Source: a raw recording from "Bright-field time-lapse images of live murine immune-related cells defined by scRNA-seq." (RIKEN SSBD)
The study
The depositors filmed single live mouse cells, then isolated each with an automated cell picker and profiled it by single-cell RNA sequencing, which gave its type. One set covers three cell lines (T cell, leukemia, hematopoietic progenitor), the other primary blood CD4+ T, CD8+ T and B cells.

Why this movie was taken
It is one of many recordings pairing a cell's appearance over time with its sequenced type; it was not chosen for a particular event. The central cell was assigned to the hematopoietic progenitor line; the three lines were apparently imaged as a mixture (inferred from the file name). Any other cell in view is of unknown type. No treatment, stimulus or control is recorded; medium, temperature and substrate are unknown. Greyscale bright field, Nikon Ti2-E, 20x objective, one focal plane, no fluorescent marker; brightness is optical contrast and depends on focus. 30 frames, 1 min apart, 0 to 29 min. The field is 32 x 32 µm, enlarged 4x from 100 x 100 px (0.08 µm per pixel as shown), with fixed contrast and no frames dropped or averaged. The crop appears re-centred on the cell in each frame (inferred), so travel across the dish cannot be read and neighbours may shift because the crop moves.

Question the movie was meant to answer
What do the shape, outline and internal texture of this cell look like over 29 min, and do they change?

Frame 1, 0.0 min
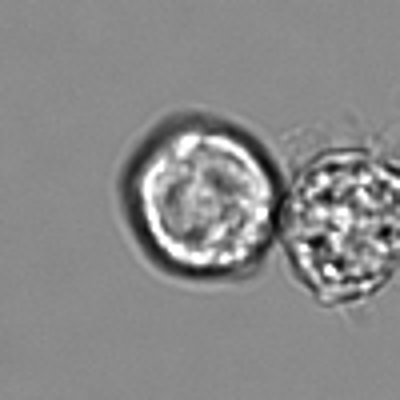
The central cell is a hematopoietic progenitor-line cell, a blood precursor that in culture usually grows loosely attached or in suspension. Cells of this kind typically have a large nucleus in a thin layer of cytoplasm, bounded by a membrane that a contractile actin-myosin cortex holds under tension. Cortical tension and osmotic balance favour a round shape, while local actin assembly or cortical weakening can push out protrusions or blebs. The recording asks whether this surface and the contents move over 29 min, before sequencing gives the cell its identity.

At the start the cell is compact and nearly round, roughly 11-13 µm across, with no extended protrusion and no division furrow. Its strong, continuous refractile rim suggests an intact, thick cell that is barely spread, although rim strength also depends on focus. The slightly angular outline and a small low-contrast bulge near the lower edge, on the neighbour's side, hint that the cortex is not uniform. The mottled interior probably combines nucleus and organelles, but no nuclear boundary can be assigned.

The cell abuts a neighbour of unknown type, whose coarse granules, thin rim and faint surface wisps suggest vacuolation, damage or a flatter, differently focused cell. Touching outlines do not establish adhesion or signalling.

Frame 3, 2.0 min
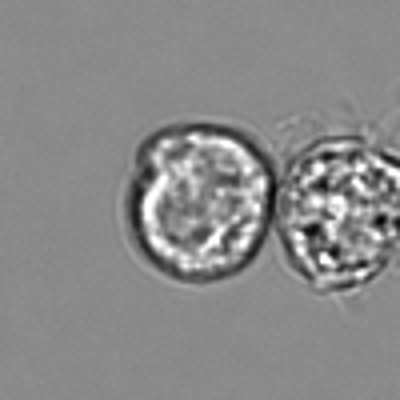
The progenitor cell's surface is active, and its cortex remodels within a minute or two. The small bulge on the neighbour's side is gone by 1 min, when the outline is smoother. By 2 min a sharp notch cuts the opposite side, next to a broad, low shoulder. Measured against the neighbour, the shoulder's flank has drawn in by about 1 µm rather than pushed out, and part of this is the whole cell shifting about 1 µm along the neighbour. The notch therefore seems to indent the surface and leave the shoulder standing, as uneven actomyosin tension pulling on a patch of cortex would do. Bright field shows only the edge, so a passing fold or tilt remains possible.

The refractile rim also thins while the neighbour's granules stay equally sharp, so a simple focus shift of the whole field is unlikely. The outline shrinks slightly rather than spreading, so a change in height or tilt fits better than flattening. The internal texture is rearranged by 1 min, then keeps much of its pattern to 2 min without turning. The neighbour keeps the same granule pattern and outline, so the shape change belongs to the progenitor. The single notch is not evidence of division.

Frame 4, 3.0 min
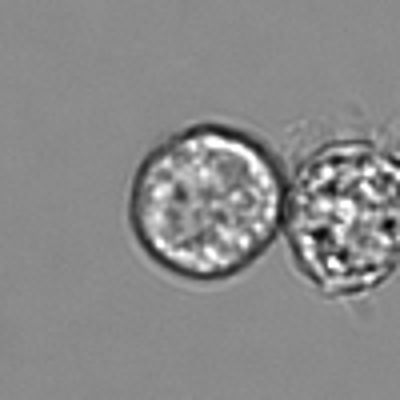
The progenitor's cortex evens out again: the notch and shoulder seen a minute ago are gone, and the cell is nearly round, with only a shallow dent left on its upper flank away from the neighbour. Measured against the neighbour's unchanged granules, the flank that held the notch has moved outward by roughly half a micrometre, so the indentation seems to have refilled rather than the shoulder simply being pulled in. Cytoplasmic pressure pushing out a briefly constricted patch, as actomyosin tension relaxed there, would explain this; rotation of the notch out of the focal plane could look similar.

The contents rearrange too, with a more even, granular texture replacing the earlier coarse streaks, consistent with cytoplasm redistributing or the cell turning. Where it faces the neighbour, the progenitor now tapers bluntly and the two outlines merge. The edge advance is too small to establish new adhesion. Quick reversal favours transient cortical remodelling over sustained polarization or division.

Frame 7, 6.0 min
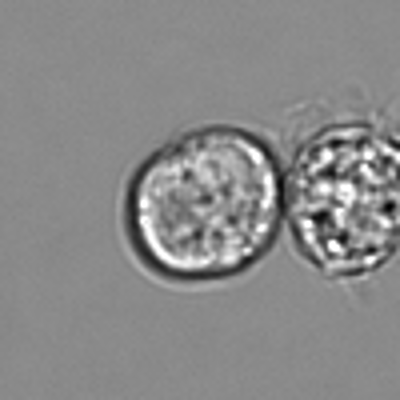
The progenitor keeps remodelling its cortex, and the deformation keeps returning to roughly the same region, the flank turned away from the neighbour. At 4 min a small pointed bump rises beside a flattened stretch; by 5 min it is gone and the outline is smooth. By 6 min that flank is flat again with a thin, broken rim, while the cell bulges opposite it behind a thick rim. This fits repeated local actomyosin contraction and relaxation, with displaced cytoplasm rounding out the slacker side, though local actin assembly or rolling could contribute. Each deformation is brief, but the recurrence hints at a mechanically uneven cortex.

Between 5 and 6 min the progenitor also shifts by about 1.5 µm along the neighbour's surface, a relative movement that re-centring alone cannot create. The outlines still meet, so it may have slid or pivoted, passively or not. The rim's partial return argues against the progressive flattening suggested at 2 min, and the neighbour's granules remain unchanged.

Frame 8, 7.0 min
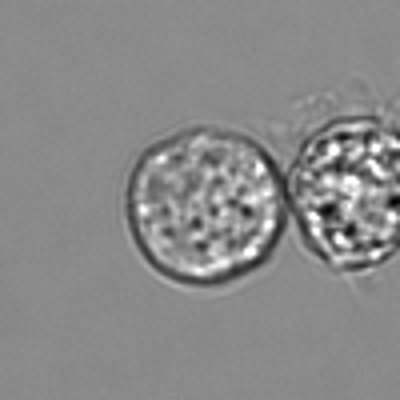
The progenitor cell relaxes back toward a round shape: the flank turned away from the neighbour, flat with a broken rim at 6 min, has refilled and its outline is nearly continuous, with only a shallow irregularity left. Refilling within a minute again fits a local easing of cortical tension that lets cytoplasm push the surface out, although a rolling cell could also carry the flat patch out of view.

The thick bright rim thins all round while the neighbour's granules stay sharp. Since it thinned and partly recovered before, the progenitor is probably changing height, tilt or roundness reversibly rather than spreading. Small, discrete dark spots replace the blurred mottling, so organelles or vesicles have moved or come into the focal plane.

The progenitor also shifts roughly 1 µm relative to the neighbour's granules, and the contact narrows between a straighter facing flank and a blunt corner. Its outline stays close against the neighbour, as sliding or pivoting would allow; whether adhesion holds them is unclear.

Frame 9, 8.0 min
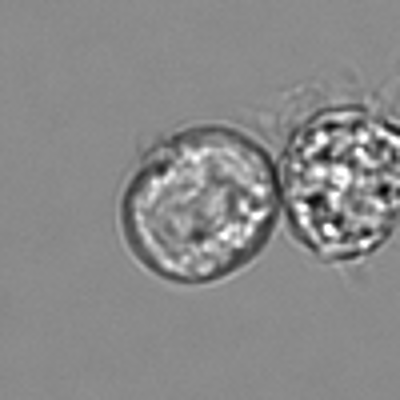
The progenitor breaks its brief roundness and deforms once more on the flank turned away from the neighbour. The rim there is interrupted by a dent, and a faint, low-contrast fringe extends about a micrometre beyond it. This may be a small bleb or thin ruffle: cytoplasm bulging through a locally weakened cortex, or a sheet pushed out by actin assembly. One frame cannot decide between them. A return to this region strengthens the idea of a persistently uneven cortex, though a turning cell could also bring an uneven patch into view.

The rim thickens again elsewhere, supporting reversible changes in height or tilt rather than steady spreading. Inside, the scattered dark spots give way to a smoother centre, with coarse granules gathered toward the lower flank near the neighbour. The smoother area may be the nucleus with organelles packed beside it, but its boundary is unclear.

The neighbour's granules keep their arrangement, and the contact persists despite a slight further relative shift.

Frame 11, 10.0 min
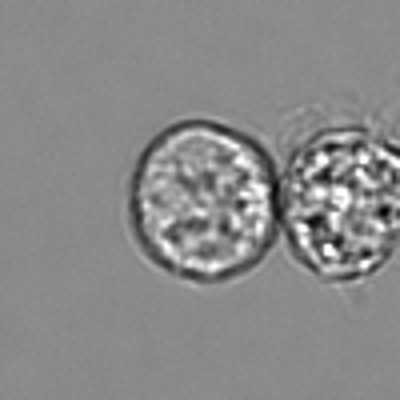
The progenitor goes through another cycle of deformation and recovery, then steps back along its neighbour. By 9 min the fringe seen at 8 min is gone, so it was short-lived. A sharp notch now cuts the flank turned away from the neighbour, with a broad, thin-rimmed lobe below it. By 10 min the notch has smoothed out and the rim is continuous. A bleb-like bulge that the cortex then pulls back or evens out would fit, though a thin actin-driven protrusion remains possible.

The notch lies further round the edge than the dent at 8 min, and between 9 and 10 min the contents appear to turn in the same sense by roughly 25°. The cell may therefore be turning, which weakens the idea of one fixed weak cortical patch.

Relative to the neighbour's unchanged granules, the progenitor retraces about 2 µm of the path it covered between 5 and 8 min, mostly after 9 min. Rolling back along the neighbour would turn its contents the other way, so the contact probably slips. The facing flank stays pressed flat against the neighbour, leaving the cell slightly elongated along the contact; weak adhesion or passive crowding could maintain this.

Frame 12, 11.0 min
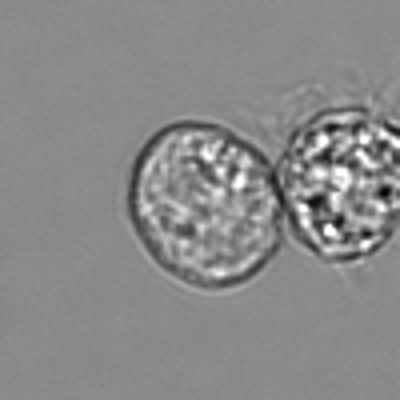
The progenitor reverses again and moves nearly 2 µm along its neighbour, measured against the neighbour's fixed granules. This recovers the ground lost since 8 min, so the cell shuttles along the contact rather than progressing steadily. It may roll as it goes: coarse granules gathered beside the contact at 10 min now seem to lie in the upper part of the facing flank, the way rolling in this direction would turn them. Rolling over so short a distance would turn the cell by less than 20°, however, and a dark patch in the opposite lower flank barely moves, so the cell is not turning as a rigid body. Cytoplasmic flow or organelle transport may contribute.

The cell also becomes more oval, about 14 by 12 µm, with a straighter flank above the contact and a rounded end beyond it. The contact stays closed, so weak adhesion or crowding could be flattening that side, though uneven cortical tension could too. No notch, bleb or furrow accompanies this. The rim thins again, probably through another change in height or tilt.

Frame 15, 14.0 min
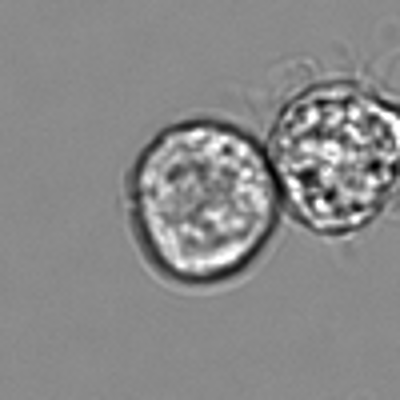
The progenitor gives up its oval shape, rounds up and then slides or pivots further along its neighbour. By 12 min the straight flank above the contact has bulged out, and it stays convex through 14 min. The earlier flattening was therefore reversible, as cytoplasm refilling a patch where cortical tension eased would allow.

Measured against the neighbour's unchanged granules, the progenitor hardly moves until 13 min, then shifts about 1.5 µm within a minute. Much of its internal pattern can be followed from 12 to 14 min, and it turns by no more than about 10°, not in the direction rolling would give. This step therefore looks like sliding over a weak or yielding contact, or passive jostling, rather than the rolling proposed at 11 min.

By 14 min the rim is thick again while the neighbour stays sharp, so the progenitor probably became taller or shifted in height. A smoother centre ringed by coarse granules may be the nucleus with organelles around it. On the flank turned away from the neighbour, a faint fringe and a break in the rim suggest another small bleb or ruffle.

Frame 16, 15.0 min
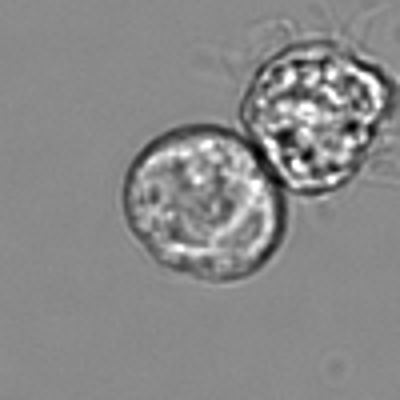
The progenitor makes its largest step so far along its neighbour, about 3.5 µm in a minute relative to the neighbour's unchanged granules. The outlines still meet, so sliding, rolling or passive jostling remains possible. The faint fringe and rim break on the flank turned away from the neighbour are gone, fitting another short-lived bleb or ruffle.

The progenitor's contents have also reorganized. A sharp internal line now runs from near the contact to the lower flank and separates off a thin-rimmed, uneven margin. Beyond the line, cytoplasm may have pushed outward past the older cortex, as in a broad bleb. The line could instead be the nuclear edge or a surface fold, since no membrane is labelled. In other rounded cells, such lobes can travel around the circumference, which might explain the apparent rotation seen earlier, but one frame cannot show this. The line lies inside a single outline without paired notches, so it is not evidence of division.

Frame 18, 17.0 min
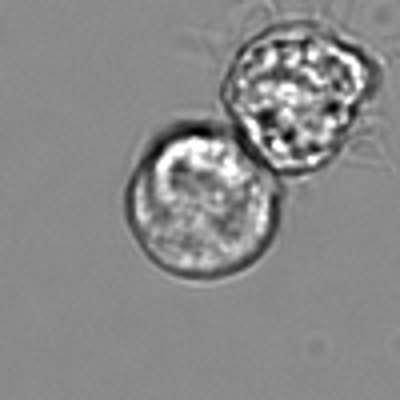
The progenitor dismantles the internal boundary seen at 15 min, then rounds up and shifts again along its neighbour. By 16 min the line is gone and the far lower flank is flatter and more angular, though the cell has barely moved. Such rapid loss fits a passing bleb or surface fold better than a stable nuclear edge, although turning could hide either. In other blebbing cells, the old cortex inside a bleb can disassemble about this fast.

By 17 min the lower flank is smoothly rounded, as easing cortical tension would allow, and the cell has moved nearly 2 µm relative to the neighbour's unchanged granules. The upper flank now has a thick, blurred rim over a strong inner band, while the remaining rim stays thin. With the neighbour still sharp, that side is probably tilted or raised, or its cortex is folded. A pale bulge interrupts the rim just beyond the contact, perhaps a new small bleb. Still no furrow forms.

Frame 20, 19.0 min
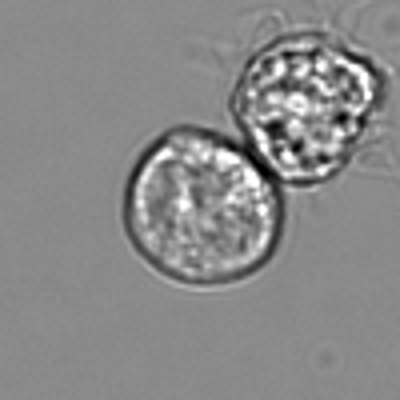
The progenitor absorbs the pale bulge beside the contact into its outline rather than visibly pulling it back. By 18 min that flank has moved outward by nearly half a micrometre, and a continuous rim replaces the break. In other blebbing cells, a new actin cortex forms under the bulged membrane (PMC5532237), which would fit here, although bright field shows only the edge. The internal pattern hardly turns between 17 and 18 min, so rotation is unlikely to have closed the gap.

Deformation then moves elsewhere. At 18 min the cell is broader, its upper outer flank is flattened and its lower flank has a thin, faintly doubled rim. By 19 min both have evened out, leaving a blunt corner at the top, and the heavy upper rim and inner band have faded.

Turning explains part of this change. Between 18 and 19 min the contents rotate together by roughly 35°, carrying the uppermost side and its coarse granules toward the contact. At the same time the progenitor steps back about 1 µm along its unchanged neighbour. The rotation has the sense rolling would give but is larger than so short a step needs, so the contact probably slips. It stays closed.

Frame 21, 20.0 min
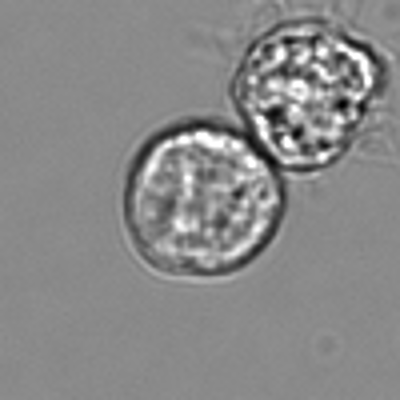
The progenitor smooths one part of its surface while loosening another. The blunt corner at its top has rounded off behind a thick, continuous rim, as evening cortical tension would allow. On the lower flank away from the neighbour, the rim has become thin and broken beside a shallow flattening, and an inner line sets off a narrow, pale margin. This resembles a small version of the 15 min margin, so cytoplasm may again be pushing the membrane off a weakened cortex. A tilt that raises the upper side could also thicken one rim and thin the other, and the edge has not clearly advanced.

Small dark spots now appear among the granules near the contact, through organelle movement or a change of focal level.

The progenitor shifts only about 0.5 µm along the neighbour, and the contact stays closed. A faint background spot keeps its spacing from the neighbour, suggesting that the progenitor is the cell that moves.

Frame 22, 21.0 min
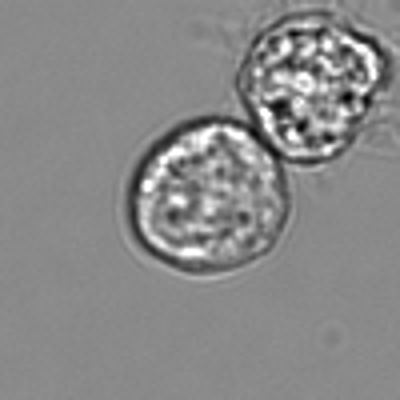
The progenitor rebuilds the flank that had loosened and weakens another. On the lower side away from the neighbour, the broken rim and pale margin of 20 min give way to a thick, continuous edge, as would be expected if the cortex re-formed and tightened there. The thin rim now lies further round, on the lower flank just beyond the contact, where the outline is blunt and a granular margin sits beneath it. Either a soft patch of cortex is travelling around the cell, or the cell has tilted so that a different side is raised. The edge does not bulge clearly, so this is not a definite new bleb.

The flank facing away from the neighbour at the top also straightens slightly, probably through uneven cortical tension. The dark spots near the contact are gone and others lie deeper in the cell, so the contents have moved or turned, but no granule can be traced across.

The progenitor shifts only about 0.5 µm relative to its unchanged neighbour, and the contact stays closed.

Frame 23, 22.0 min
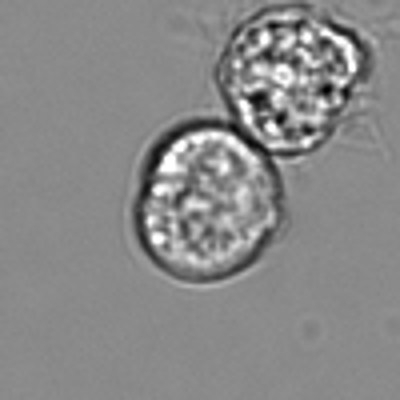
The progenitor firms up most of the flank that looked soft a minute ago, but a small weak spot remains. The lower margin beyond the contact now has a darker, continuous rim, as a re-formed cortex would give. Further up that flank the rim breaks at a small step, with a faint fringe reaching less than a micrometre outside it. This could be a small bleb leaking through the soft patch suspected at 21 min, or a thin actin-driven ruffle. A shallow dent on the opposite flank, and a change to a slightly oval shape of about 11.5 by 13 µm, suggest that cortical tension is uneven in more than one place.

Coarse granules now line the flank away from the neighbour, so the contents have flowed or turned.

The progenitor also moves nearly 2 µm along its neighbour, ending the slow stretch since 18 min. The neighbour keeps its spacing from the background spot, again indicating that the progenitor moves. The contact stays closed, as sliding or rolling, active or passive, would allow.

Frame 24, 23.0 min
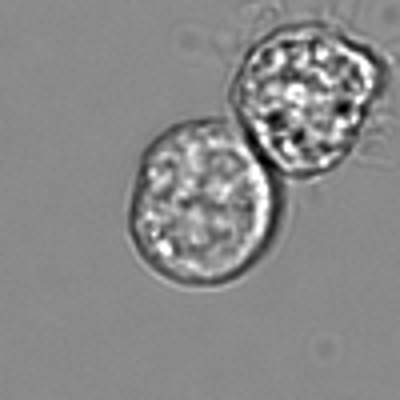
The progenitor seals the weak spot beyond the contact while its upper flank softens. The small step and fringe of 22 min are gone, replaced by a thick, continuous rim with a strong inner band. This fits a cortex that has re-formed and tightened under a short-lived bleb or ruffle. On the upper side the heavy rim has thinned, fades out just above the contact and has become flatter, with a blunt corner. Because thick and thin rims have almost swapped sides while the neighbour stays sharp, tilting or rolling may explain much of this without a change in cortical strength.

Most of the coarse granules along the far flank have dispersed or left focus. A bright one remains low on that side in nearly its former place, which argues against a large rigid turn.

The progenitor slides or pivots back along the neighbour by about 2 µm, cancelling the step it made a minute earlier, so its movement around the neighbour is not steady. The neighbour keeps its place against the background, so the progenitor is the cell that moves, and the contact stays closed. The neighbour's granules keep their arrangement, but the wisps around it have rearranged, so they may be thin, mobile cell processes or loose drifting material.

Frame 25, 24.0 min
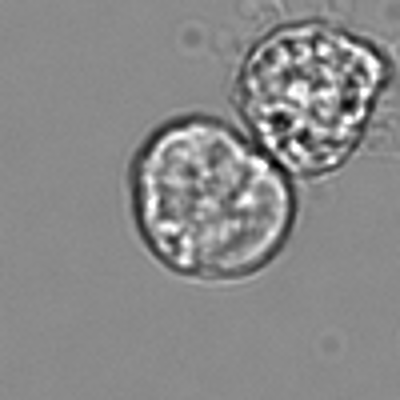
The progenitor stays oval but changes the direction of its stretch, and seems to push its cytoplasm out into a broad lobe just beyond the contact. It measures about 12.5 by 14 µm, its long axis having swung round to lie roughly parallel to the contact, and the flank beyond the contact advances by nearly 1 µm against the background. That lobe looks smoother and poorer in granules than the rest of the cell. A pale gap in the lower rim and a bright inward kink of the inner band at the contact mark its two ends. A broad bleb, with fluid cytoplasm filling a slackened stretch of cortex, would fit and recalls the 15 min margin; rolling remains possible. The outer outline is not pinched at either end, so this is not a furrow.

The upper rim is thick again, making the softening suggested at 23 min more likely a brief tilt. Coarse granules stay clustered at the lower far flank, which argues against a large turn. The progenitor as a whole hardly shifts, and the contact stays closed. Some of the neighbour's granules near its lower margin begin to rearrange, although its outline is still the same.

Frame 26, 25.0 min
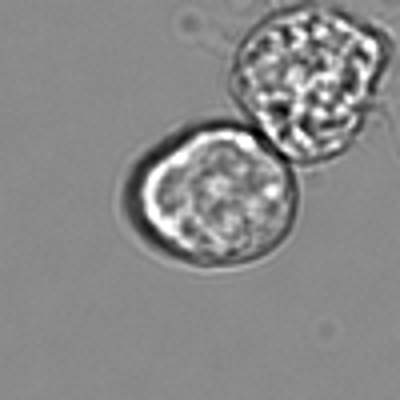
The progenitor dissolves the lobe it formed a minute ago while remaining oval, now about 14 by 11.5-12 µm with its long axis swung toward its far end. The inward kink at the contact and the gap in the lower rim have gone, and the formerly smooth region now has mottled contents and a bright granule. Mixing of cytoplasm as the old cortex breaks down would fit, much as when the 15 min line vanished. The outer edge there has not pulled back, so the lobe was probably absorbed, although turning could also hide its boundary.

Relative to the background spots, the upper flank draws in by about 1.5-2 µm and straightens, while the far end and the side beyond the contact advance by up to about half a micrometre. Local cortical contraction could displace cytoplasm this way. The rim becomes very thick at the far end and thin beyond the contact, so tilting probably contributes.

The neighbour, steady until now apart from a few shifting granules, is clearly changing too. Its granules rearrange widely, some dark ones lengthen into short bars, and a small notch opens in its free lower margin. It may be starting to roll or remodel. The contact stays closed, and no furrow appears in the progenitor.

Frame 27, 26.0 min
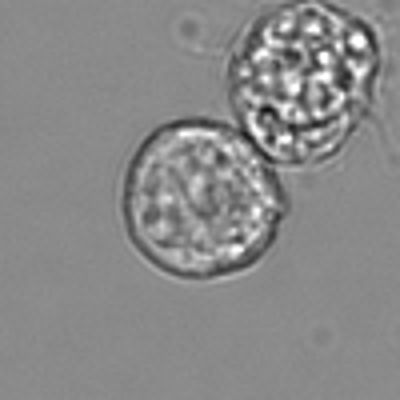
The progenitor reverses its stretch and rounds up, from roughly 14 by 12 µm to about 13 µm each way. Against the background spots, the end beyond the contact draws in by nearly 1 µm, while the straight upper flank bulges out again and the lower flank advances by about half a micrometre. Cortical contraction at one end, pushing cytoplasm toward slacker flanks, would explain this. A small pointed bump beside a nick in the rim remains on the retracting side, perhaps a membrane fold, a small bleb or a thin ruffle. Fine granules line the cortex behind it, and no furrow forms.

The neighbour's remodelling, begun over the last two minutes, goes further: its granules rearrange again, a dark curved band appears, its protruding outer corner pulls in by roughly half a micrometre, and the fan of wisps on its free side is reduced to a single trailing strand. It may have rolled or contracted while withdrawing these processes. Its granules no longer serve as a fixed reference. Because both cells change together, a slight focus shift could explain part of the progenitor's rim thinning and new texture, though not its changed proportions. The contact stays closed.

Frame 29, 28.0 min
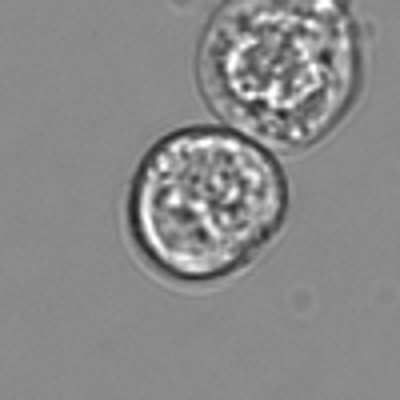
The progenitor goes through another quick stretch and recovery. By 27 min the pointed bump has gone and the cell is oval, about 14 by 12 µm, with a shallow dent on its upper flank and a straightened lower flank. By 28 min the dent has refilled and the cell is rounder and more compact, near 12.5 µm, as stronger, more even cortical tension would allow. Its heavier rim suggests it has also become taller or shifted in height. The lower flank beyond the contact keeps a broken rim and no furrow forms.

The neighbour remodels further. Its dark band broadens by 27 min; by 28 min its granules gather into an inner ring inside a smooth, pale margin, and it has widened from just under 12 to about 13 µm. It may be flattening, blebbing broadly or swelling. Its rim thins while the progenitor's thickens, so matching focus changes are unlikely, though a focus shift could affect cells at different heights oppositely.

Against the background spots, the progenitor moves by roughly 3.5 µm in two minutes, partly along the neighbour and partly away from it. The neighbour's near edge advances about 1.5 µm toward it over the same time, so the expanding neighbour may be pushing the progenitor aside. The outlines still appear to meet.

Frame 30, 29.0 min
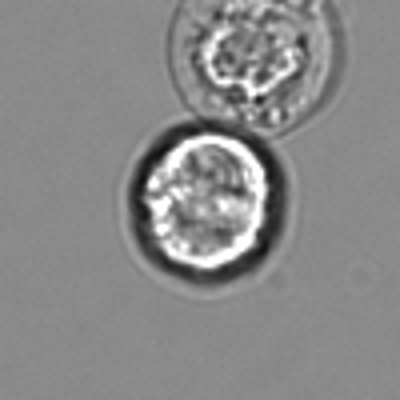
The progenitor abruptly rounds up or lifts, the strongest change of this kind in the movie. Within a minute its rim becomes a broad dark band, over a micrometre thick, around a nearly complete bright ring, and the broken lower flank seen at 28 min is closed. Stronger, more even cortical tension drawing the cell toward a sphere would fit, as would reduced contact with the substrate, or the cell simply rising. The neighbour's granules stay sharp, so a focus shift of the whole field is unlikely. The ring is probably the thick cell bending light, not a nuclear edge. Coarse granules interrupt it on the flank away from the neighbour, and no furrow forms.

The neighbour's granule ring moves with the background spots while the progenitor slides or rolls about 2.5 µm past it, their outlines still meeting. The neighbour's pale margin widens slightly more, continuing its flattening, broad blebbing or swelling.

Over 29 min the progenitor stays compact, with repeated, reversible surface changes; whether this last one lasts is unknown.

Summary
The progenitor-line cell behaves like a rounded, weakly spread cell whose surface is repeatedly deformed and restored. Probably an uneven actomyosin cortex lets cytoplasm push out slack patches, which then re-form or retract, but actin is unlabelled and turning can mimic some of this.

The cell starts compact behind a thick rim (0 min). Notches, dents and small fringes then come and go within one to two minutes (2-10 min, with a clear fringe at 8 min). They first recur on the flank away from the neighbour, then appear elsewhere. Broader, smoother lobes or margins appear at 15 and 24 min and vanish by the next frame. The cell is briefly oval at 11 and 27 min and stays oval from 22 to 25 min while the direction of the stretch changes, rounding up each time. Rim strength fluctuates and ends, at 29 min, about as strong as it began, when the cell probably rounds up or rises. Meanwhile the progenitor works its way around its neighbour in uneven steps, with reversals at 8-10, 18-19 and 22-23 min. The neighbour holds its place and granule pattern until about 23 min, then remodels, so their late relative movement cannot be credited to the progenitor alone.

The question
The movie answers this partly: clearly for shape and outline, less so for contents. The progenitor stays compact, about 11.5-14 µm across, and never shows a long protrusion or furrow. Its outline changes from nearly round (0 min) to dented with a fringe (8 min), round (17 min), oval and blunt-cornered (23 min) and nearly round again (29 min). Its mottled, granular interior rearranges between many frames, but the pattern persists without much turning at 12-14 min and rotates by about 35° at 18-19 min. No nucleus or organelle can be identified. Organelle movement, turning and height changes often look alike in one focal plane, and one-minute sampling misses how each bulge grows. A lone progenitor-line cell elsewhere in the dataset makes similar notches and brief ovals, so contact is not needed for them, but a few cells cannot show what is typical.

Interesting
1. The progenitor circles its neighbour: the direction to the neighbour changes by nearly 90° over 29 min, about 60° of it before the neighbour clearly remodels at 25 min, while their outlines keep meeting. Against a background spot, the neighbour stays put from 15 to 24 min, so the progenitor is the one moving. It slides without matching rotation at 13-14 min and turns more than its step needs at 18-19 min, so simple rolling does not explain the path; crawling over a weak adhesion or passive jostling remain. Test with adhesion-blocking antibodies, myosin or actin inhibitors, and paired beads as a drift control.

2. The neighbour loses its thin wisps as it remodels. A fan of them on its free side at 17-24 min shrinks to one strand by 26 min and is gone at 29 min, when a smooth, pale margin surrounds gathered granules. Processes may have been withdrawn or stretched into a swelling or flattening membrane, possibly early injury. A leukemia-line cell from the same plate number has similar granules and wisps, a resemblance that does not identify this cell. I am confident of the change, not of its meaning. Test with membrane and viability dyes in three dimensions.

3. The progenitor's rim repeatedly thins and thickens while the neighbour stays sharp, suggesting reversible changes in height or tilt (moderate confidence). Focus stacks or quantitative phase imaging, with a labelled cortex, would separate lifting from rounding and blebbing.

